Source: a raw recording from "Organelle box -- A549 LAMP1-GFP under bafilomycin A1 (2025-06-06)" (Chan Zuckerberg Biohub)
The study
Live, uninfected A549 human lung adenocarcinoma cells, endogenously GFP-tagged at LAMP1 (lysosome marker), were given bafilomycin A1 (5 or 50 nM), which blocks lysosomal acidification, or DMSO vehicle, about 3 h or 20 h before 3D spinning-disk confocal imaging. There are six conditions, one well each, with nine fields per well; fields of one well may overlap and are not independent replicates.

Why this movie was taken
It is one vehicle-control field, given DMSO and no bafilomycin 20 h before the first frame, for comparison with the treated wells. Panels: top left LAMP1-GFP; top right brightfield, one plane; bottom left nuclear stain; bottom right merge, GFP green and nuclei magenta. Only 4 frames, at 20, 21.65, 22.65 and 23.65 h after treatment; 0.349 µm per pixel. GFP is a maximum projection that may not span the cells' whole depth. Fluorescence is reduced in size and shown at gamma 0.7 with fixed contrast; the brightest parts can saturate. Bleaching, drift and focus are not corrected. Cells can move, divide or detach unseen between frames. The field was not chosen for what it shows.

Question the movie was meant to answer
In vehicle-treated cells, what do the LAMP1-GFP signal, the cells and their nuclei look like, and does anything change over the four frames?

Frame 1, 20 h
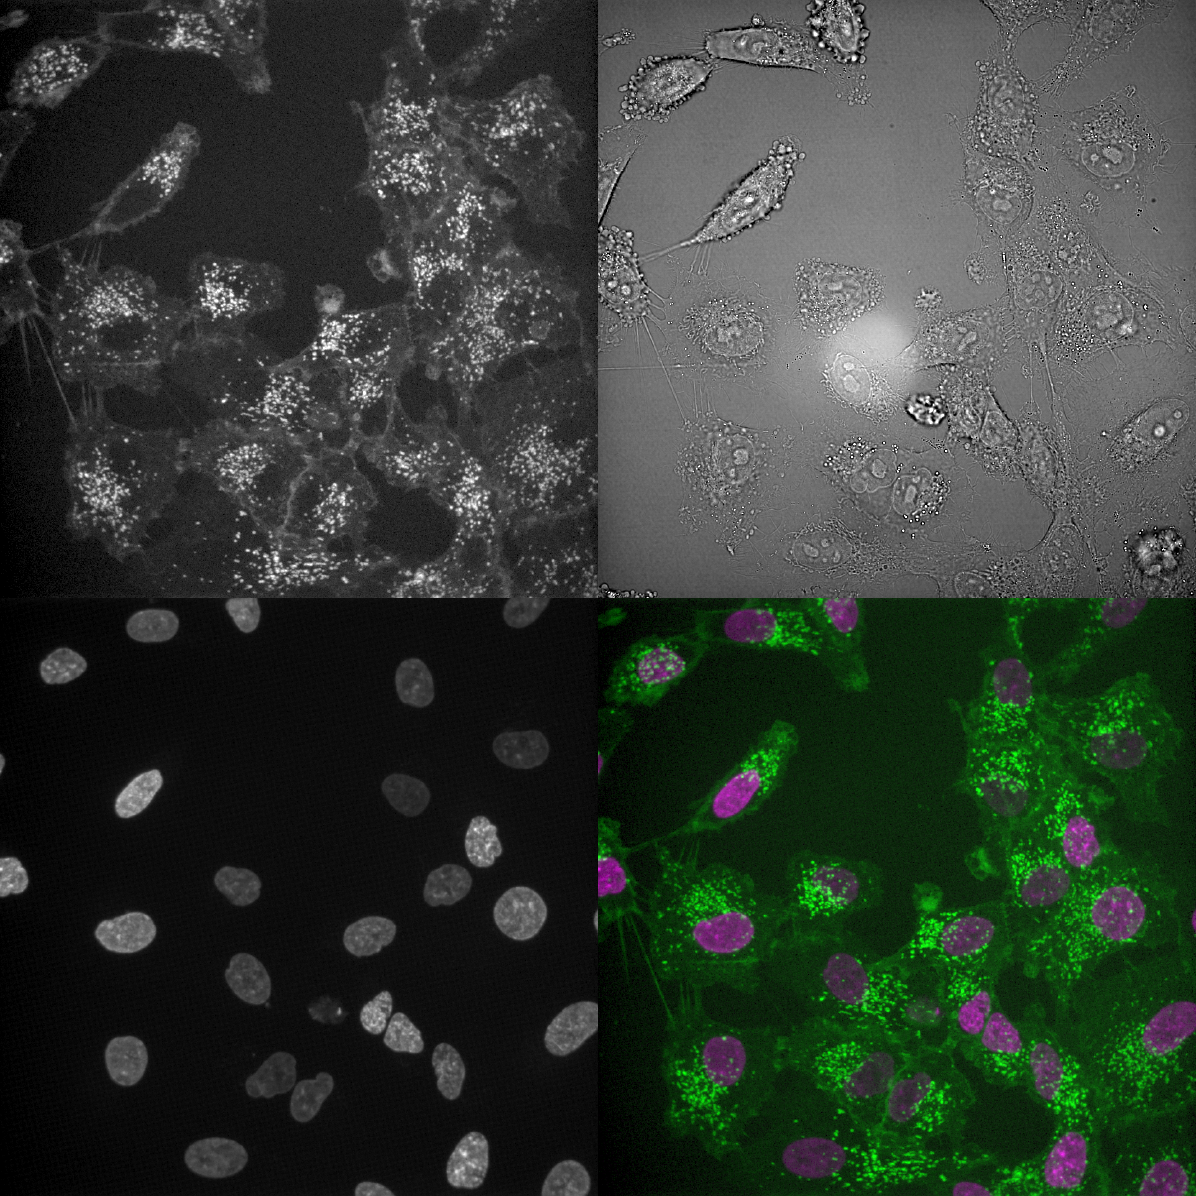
These A549 cells carry GFP on LAMP1, a heavily glycosylated membrane protein of lysosomes and late endosomes, so the reporter shows where those membranes are, not how acidic or degradative they are. Normally the V-ATPase pumps protons into the lysosome to activate its hydrolases, while microtubule motors set its position: dynein draws it toward the cell centre and kinesins carry it outward. Bafilomycin blocks the pump in the sister wells. These cells received only DMSO, so they show the baseline and its drift.

At 20 h, most cells hold many small, separate LAMP1 puncta, densest beside or around the nucleus and sparser toward the edge, as expected if minus-end transport gathers them near the centrosome. Fainter LAMP1 signal outlines cell margins and thin processes, probably a small plasma-membrane pool.

The cells are subconfluent, and most are spread and touching neighbours. Several of the less spread ones, including a narrow elongated cell in the gap and its neighbours, are studded with small round blebs, where contractile cortex probably pushes membrane off its support; recent handling or cooling could cause this without the drug. Thin fibres trailing from some edges are probably retraction fibres. Nuclei are mostly smooth ovals, a few are lobed, and none shows clearly condensed mitotic chromosomes; two small, bright nuclei about 12 µm apart could be recent daughters. One shrunken, granular body coincides with a dim, irregular nuclear remnant, probably a dying or dead cell. A larger granular clump at the field's edge has no nuclear stain of its own and may be debris.

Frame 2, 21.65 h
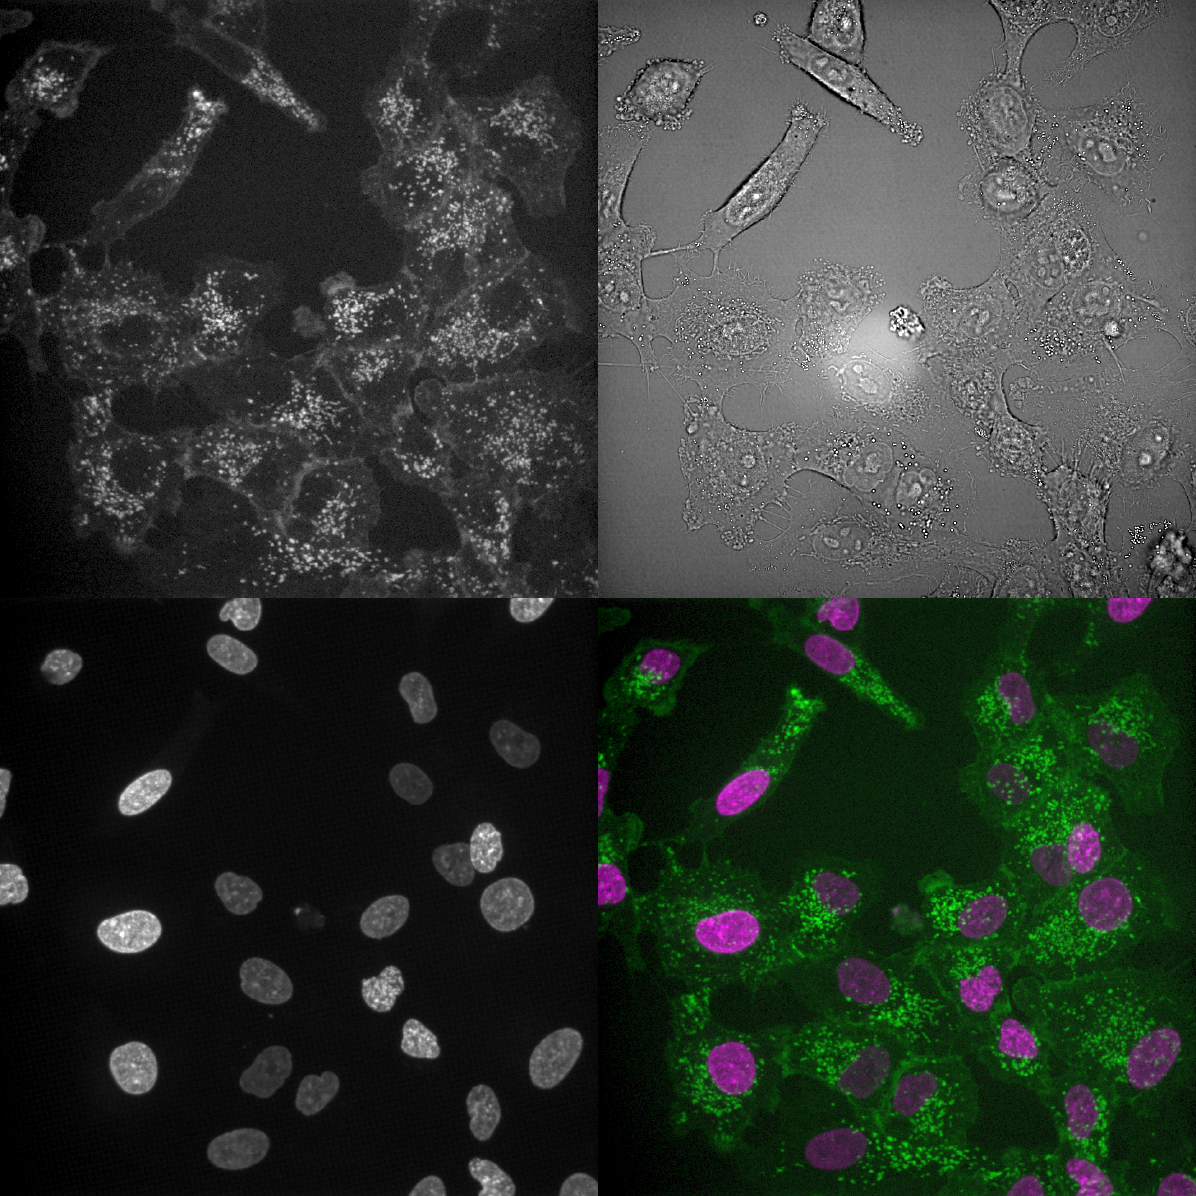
The cells now recover spread shape: most of the blebs of the first frame are gone, and only the upper-left cell still carries many, so that blebbing was largely reversible. Near the top, what appears to be one cell carries its nucleus about 30 µm and stretches into a spindle roughly 60 µm long, with most LAMP1 puncta ahead of the nucleus. The isolated elongated cell loses its blebs and barely moves its nucleus, but its far process advances about 12 µm; puncta spread along it and gather at the tip, so their average position moves from about 13 to 28 µm ahead of the nucleus. Kinesin-driven transport along microtubules probably contributes, although LAMP1 alone cannot separate transport from movement with the cytoplasm. A broad cell just below it also scatters puncta that had clustered beside its nucleus. They stay small and discrete, so position changes without obvious swelling.

The two small adjacent nuclei move apart from about 12 to 22 µm, which fits daughters respreading after division but could simply be migration. The granular corpse and its nuclear remnant shift together by about 30 µm, suggesting a loosely attached body pushed by neighbours or fluid. A few nuclei stain about twice as brightly while many hardly change, perhaps from uneven, continuing dye uptake, so this need not mean more DNA. LAMP1 is already somewhat dimmer, which bleaching could explain.

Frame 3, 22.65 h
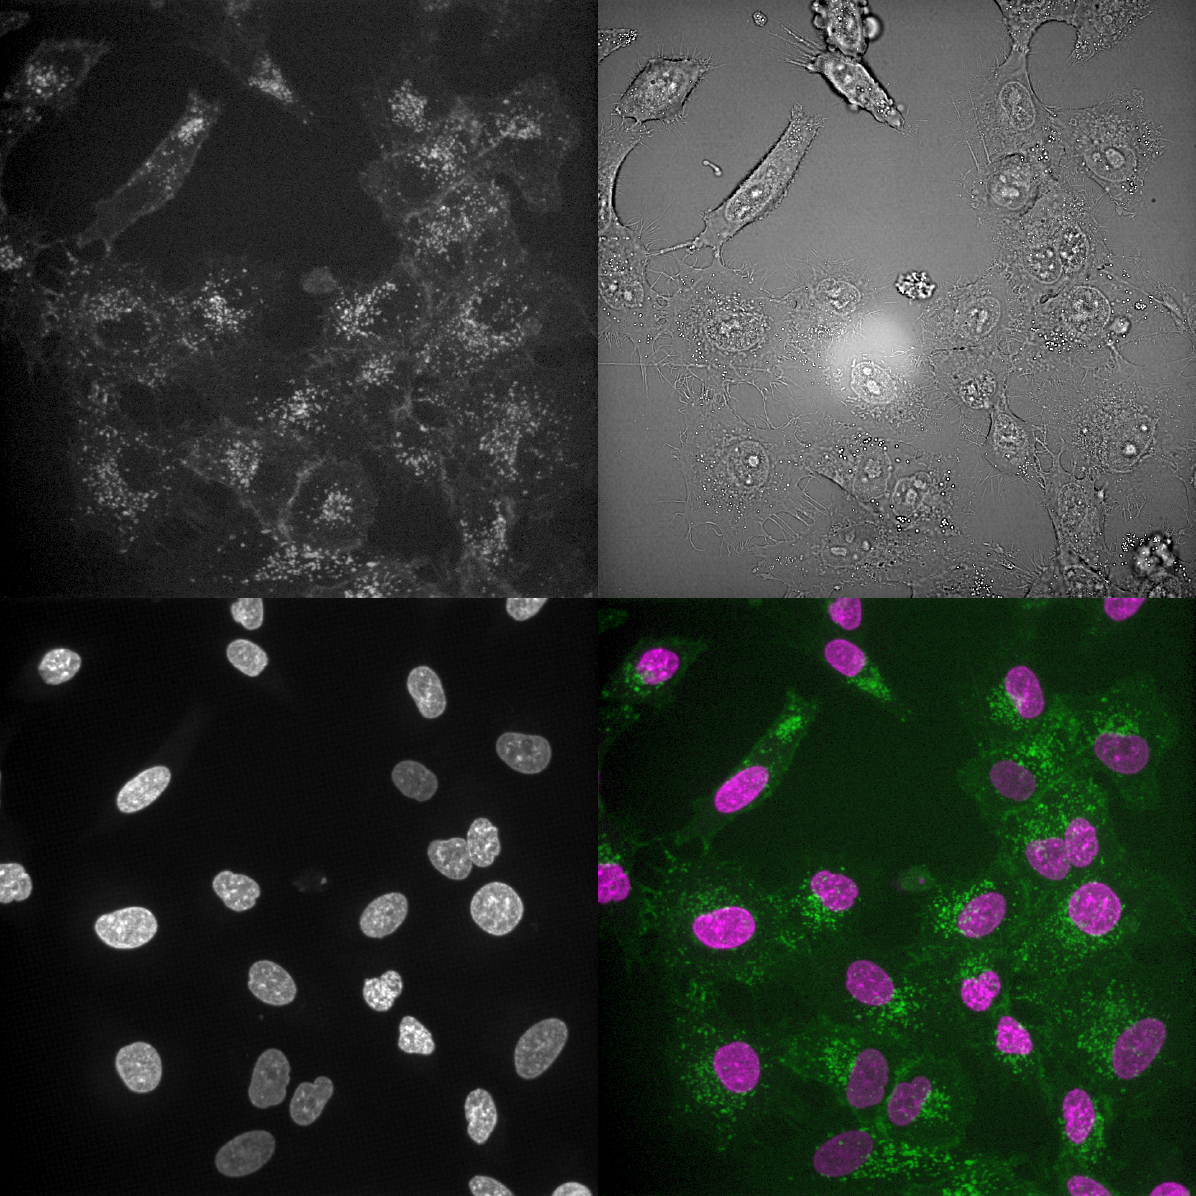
The cells keep remodelling, now with contraction as well as extension. The spindle cell near the top shortens from about 60 to 40 µm: its rear pulls in, leaving thin fibres, its nucleus moves only about 5 µm, and its LAMP1 puncta pack into a shorter front. That fits actomyosin contraction with loss of rear adhesion. Its upper neighbour, blebbed at 20 h and smooth at 21.65 h, blebs again with larger blebs, from contractility or early injury; its nucleus is lobed but not clearly condensed. The upper-left cell instead loses its blebs and shows fine spikes along its edge, so neighbouring cells take opposite courses.

In the isolated elongated cell, the tip cluster retreats about 10 µm while tip and nucleus hardly move. LAMP1 organelles therefore shift within the cell, probably by dynein-driven return or inward cytoplasmic flow, and the earlier tip gathering was reversible.

In the bottom cell, thread-like organelles that surrounded the nucleus in brightfield, probably mitochondria, are now sparse among small round bodies, which suggests fragmentation or rounding unless a focus shift hides the threads. The small, bright pair of nuclei stops separating, leaving the daughter idea unproven. The corpse drifts about 13 µm. Almost all nuclei brighten, consistent with dye uptake, while LAMP1 dims further; bleaching or focus could explain that, so it does not show lysosome loss. Puncta remain small.

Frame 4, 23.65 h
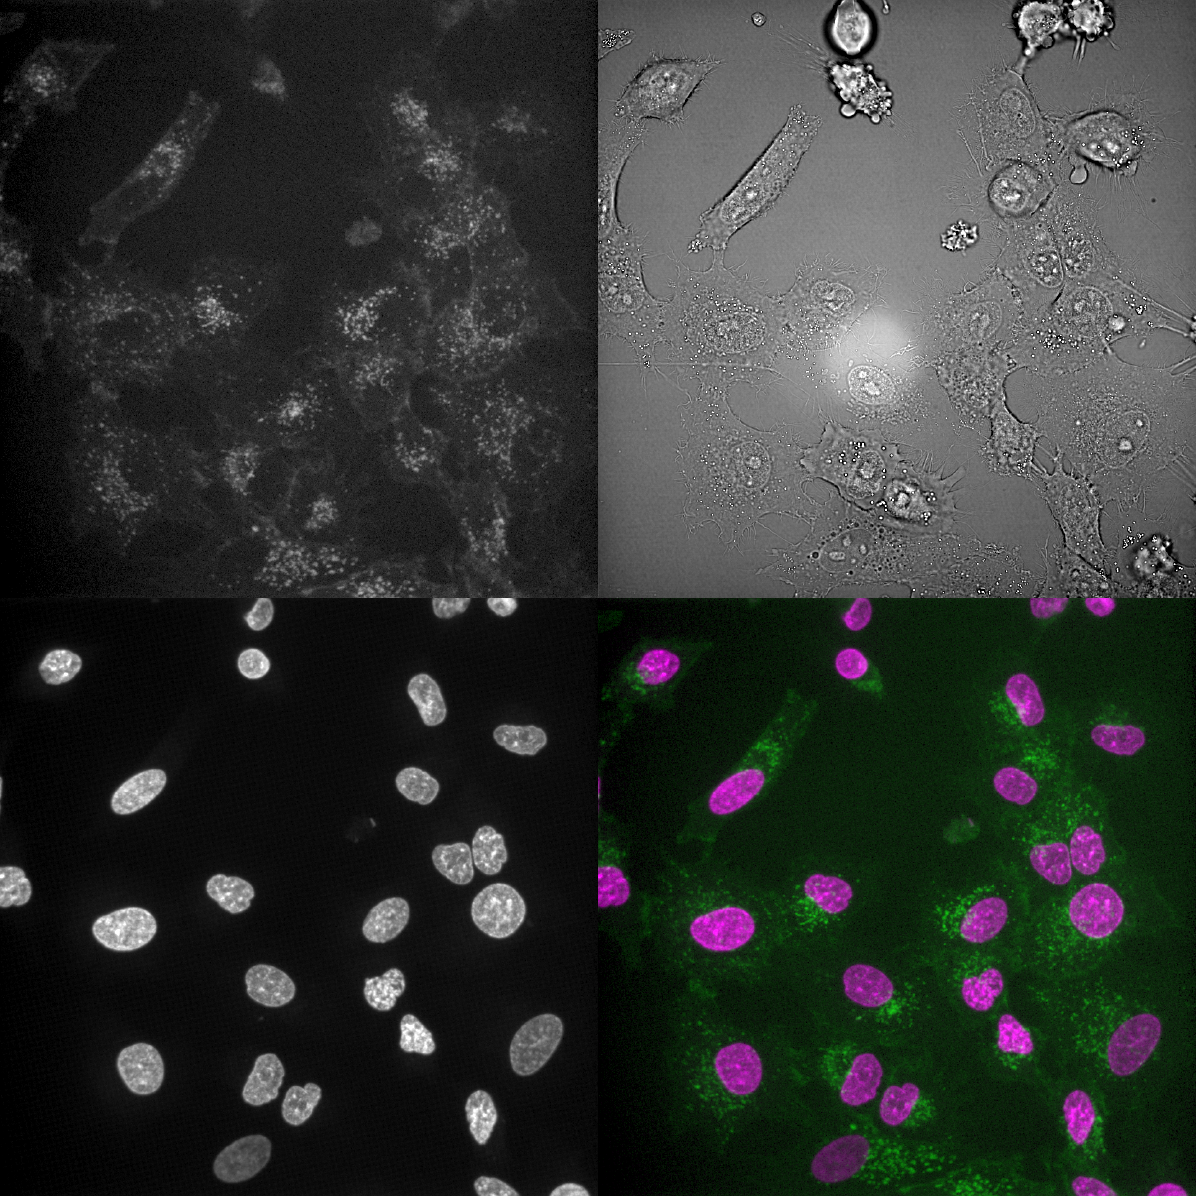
Several cells now lose spread area without the drug, probably as actomyosin contraction outpulls adhesion. The former spindle cell near the top rounds up to about 30 µm under a coat of blebs; its nucleus shrinks by about a fifth and becomes round, and LAMP1 packs into a compact, blurred patch. Its upper neighbour loses its blebs but draws up into a smooth, highly refractile ball, so it is detaching or injured rather than recovering. At the upper edge, two cells that had been flat become rounded and blebbing, one still tied to a neighbour by a thin bridge. Neither mitotic chromosomes nor nuclear fragments are visible, so early death or light/dye stress is likely but unproven. A broad cell on the right and a lower pair retract, leaving spiky fibres. The right cell's nucleus narrows and loses about a fifth of its area with little change in total stain, as compaction would give. The lower pair's nuclei shrink only about 10% while total stain rises by roughly half, so compaction alone does not explain them and dye uptake probably continues.

In the isolated elongated cell, the thin process to its neighbour is gone, and the LAMP1 cluster loosens and moves roughly 10 µm farther toward an almost stationary nucleus. Around the bottom cell's nucleus, where thread-like organelles lay earlier, many round, dark bodies up to about 2.5 µm wide now appear in brightfield without matching LAMP1 rings; they could be swollen mitochondria or fluid-filled endosomes. LAMP1 dims further, still compatible with bleaching or focus. The corpse shifts another 23 µm.

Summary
LAMP1-GFP marks late endosomal and lysosomal membranes, whose position probably reflects kinesin and dynein transport plus the cell's own shape changes. At 20 h, most vehicle-treated A549 cells hold many small puncta, densest near the nucleus, but several less spread cells already bleb. By 21.65 h, most of those blebs are gone and cells have moved and stretched; in the isolated elongated cell, puncta extend to the far tip, then shift back about 10 µm per frame toward an almost stationary nucleus at 22.65 and 23.65 h. The spindle cell near the top shortens from about 60 to 40 µm at 22.65 h, and by 23.65 h it is rounded, blebbing and compact in LAMP1. Several other cells also round or retract, probably as actomyosin tension outpulls adhesion. One corpse persists from the start, and no division is confirmed. LAMP1 dims to about half while most nuclei stain about twice as brightly; bleaching or focus and dye uptake could explain these trends. Puncta stay small and discrete where they can be resolved.

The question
The movie answers this partly. The 20 h frame gives the clearest LAMP1 baseline: mostly spread, touching cells, mostly smooth oval nuclei with a few lobed, and numerous separate puncta without obvious swelling, although blebs show that some cells are already stressed. Change does occur: puncta redistribute (21.65 to 23.65 h), cells contract (22.65 and especially 23.65 h), some nuclei narrow or round, LAMP1 dims and nuclear stain rises. Three other fields of this vehicle well, some possibly overlapping, go further, with many cells rounded and blebbing by 23.65 h. One field given vehicle for 3 h and one given 50 nM bafilomycin for 20 h stay mostly spread, so the late frames here are a compromised control and bafilomycin is not needed for this injury. LAMP1 also dims in those two fields, which favours an imaging cause. Treated wells need time-matched comparison, and LAMP1 reports neither acidity nor degradation. Four frames cannot establish death rate, transport mechanism or a vehicle effect, since there is no untreated control here.

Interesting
1. Blebbing appears in two phases. At 20 h, isolated upper-left cells and others bleb and most later smooth; from 22.65 h, and mainly at 23.65 h, cells bleb or round up. The spindle cell's upper neighbour blebs, smooths, blebs again and ends as a refractile ball. Handling stress followed by light or dye stress is possible; in other cells, a live nuclear dye (Hoechst) slowed proliferation at 57 nM [PMC11468280], but the dye here is not named. Confidence is high in the shapes and low in the cause. Unstained or rarely imaged fields, a caspase reporter and ROCK inhibition would test it.

2. Nuclei stain unevenly at 20 h, and many dim ones catch up, but the bottom cell's nucleus, mid-range at first, brightens only about 30% and ends as the dimmest intact one. Cells may differ in dye entry or efflux; Hoechst-excluding A549 cells express more of the exporter ABCG2 [PMC2234429]. Confidence is moderate in the pattern and low in the mechanism. Ko143, if the dye is an ABCG2 substrate, and fixed-cell DNA staining would separate efflux from DNA content.

3. In the same bottom cell, thread-like organelles, probably mitochondria, surround the nucleus at 20 and 21.65 h, become sparse at 22.65 h and give way to many round, dark bodies by 23.65 h, without matching LAMP1 rings. Swollen mitochondria would fit the stress elsewhere; macropinosomes or swollen endosomes remain possible. Confidence is moderate in the change and low in identity. A mitochondrial potential dye with dextran uptake and LAMP1 z-stacks would decide.

